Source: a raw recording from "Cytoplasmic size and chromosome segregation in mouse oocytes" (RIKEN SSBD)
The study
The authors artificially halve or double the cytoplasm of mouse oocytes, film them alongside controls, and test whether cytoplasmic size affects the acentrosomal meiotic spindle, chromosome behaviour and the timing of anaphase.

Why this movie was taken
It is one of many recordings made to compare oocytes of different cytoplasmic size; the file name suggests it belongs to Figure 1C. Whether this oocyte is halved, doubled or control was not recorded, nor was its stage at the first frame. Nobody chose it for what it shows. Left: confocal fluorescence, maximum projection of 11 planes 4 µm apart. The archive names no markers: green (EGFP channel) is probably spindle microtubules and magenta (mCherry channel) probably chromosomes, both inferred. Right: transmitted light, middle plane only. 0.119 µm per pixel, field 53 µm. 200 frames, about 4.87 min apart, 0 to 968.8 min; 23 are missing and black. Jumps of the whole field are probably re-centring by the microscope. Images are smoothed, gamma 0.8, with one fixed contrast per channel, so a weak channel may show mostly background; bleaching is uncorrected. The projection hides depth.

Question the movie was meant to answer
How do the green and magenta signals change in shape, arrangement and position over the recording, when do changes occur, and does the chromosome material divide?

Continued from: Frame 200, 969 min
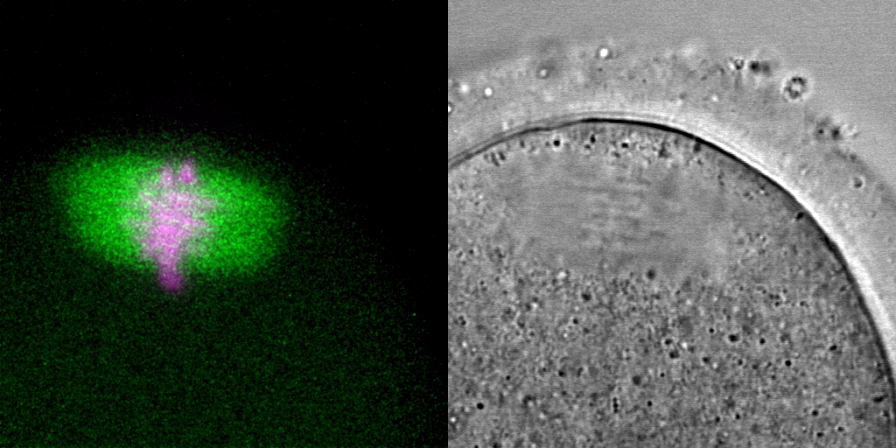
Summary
A mouse oocyte waits in prophase I until CDK1 activity rises; chromosomes then direct acentrosomal spindle assembly. This oocyte kept its nucleus and nucleolus for over seven hours, while the envelope repeatedly deformed and recovered. Its chromatin formed scattered foci without a ring round the nucleolus, resembling the less competent NSN state. From about 336 to 394 min a probable microtubule-organizing centre pressed against the nucleus. Chromatin foci dissolved by 414–438 min, and the nucleus broke down between 438 and 453 min, exposing condensed chromosomes. A microtubule ball formed by 477 min, and by 550 min bivalents covered its surface. The mass became bipolar around 560–584 min. Most bivalents reached a belt by 643 min, several in a rush after 633 min, and the last aligned by 696 min. The plate stayed dynamic: bivalents slipped outward near 750 and 828 min and returned. The spindle centre neared the imaged cortex, from about 22 µm at 550 min to 14 µm at 643 min, 11.5 µm at 774 min and 11 µm at 969 min. Its offset from the cell centre grew while the imaged outline changed little, so real migration is likely, though depth is hidden. The oocyte ended in metaphase I.

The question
The movie answers this partly. The probable chromosome marker goes from a diffuse nuclear signal with foci (0, 375 min) to condensed threads at 448 min, scattered bivalents around the spindle (584 min) and an equatorial plate (730 min). The probable microtubule marker goes from diffuse cytoplasm to a ball (477–497 min), then a barrel with blunt poles, 32 µm long until 633 min and about 27 µm once the plate forms. No chromosome division is seen: at 969 min the chromosomes remain one plate with a protruding bivalent, with no separated sets and no visible polar body. About 8.7 h had passed since breakdown; three companion oocytes from the study divided roughly 10–14 h after theirs, so anaphase could follow later. One oocyte of unrecorded treatment cannot show an effect of cytoplasmic size; its diameter of about 65–70 µm argues against doubling, and the companions' 50–57 µm makes halving less likely.

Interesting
1. Bivalents leave the equatorial edge and return (740–808 min, 828–862 min), and one protrudes again from 949 min. Their kinetochores may stay attached while peripheral fibres are unbalanced. The excursions are clear; the attachment is a guess. Cold-stable kinetochore fibres, a kinetochore marker and MAD2 imaging could test attachment and checkpoint signalling.

2. The spindle approaches the cortex side-on, staying nearly parallel to it from about 590 min. In other work, one pole usually leads, although parallel metaphase spindles are also reported (PMC6168559). Actin may draw the whole spindle sideways; confidence is moderate. Whole-cell imaging with a cortical marker, with and without actin or formin-2 disruption, would test this.

3. The nucleus deforms for hours before breaking down late, whereas the companions break down within about 30 min of recording. Cytoplasmic actin or microtubules may drive the deformation. The delay may reflect lingering cAMP–PKA inhibition or poor CDK1 activation; an NSN state alone delays breakdown by only about 17 min on average (PMC4016838). Separate actin and microtubule inhibition would test the forces, and CDK1 and PKA sensors with recorded inhibitor washout would test the delay.

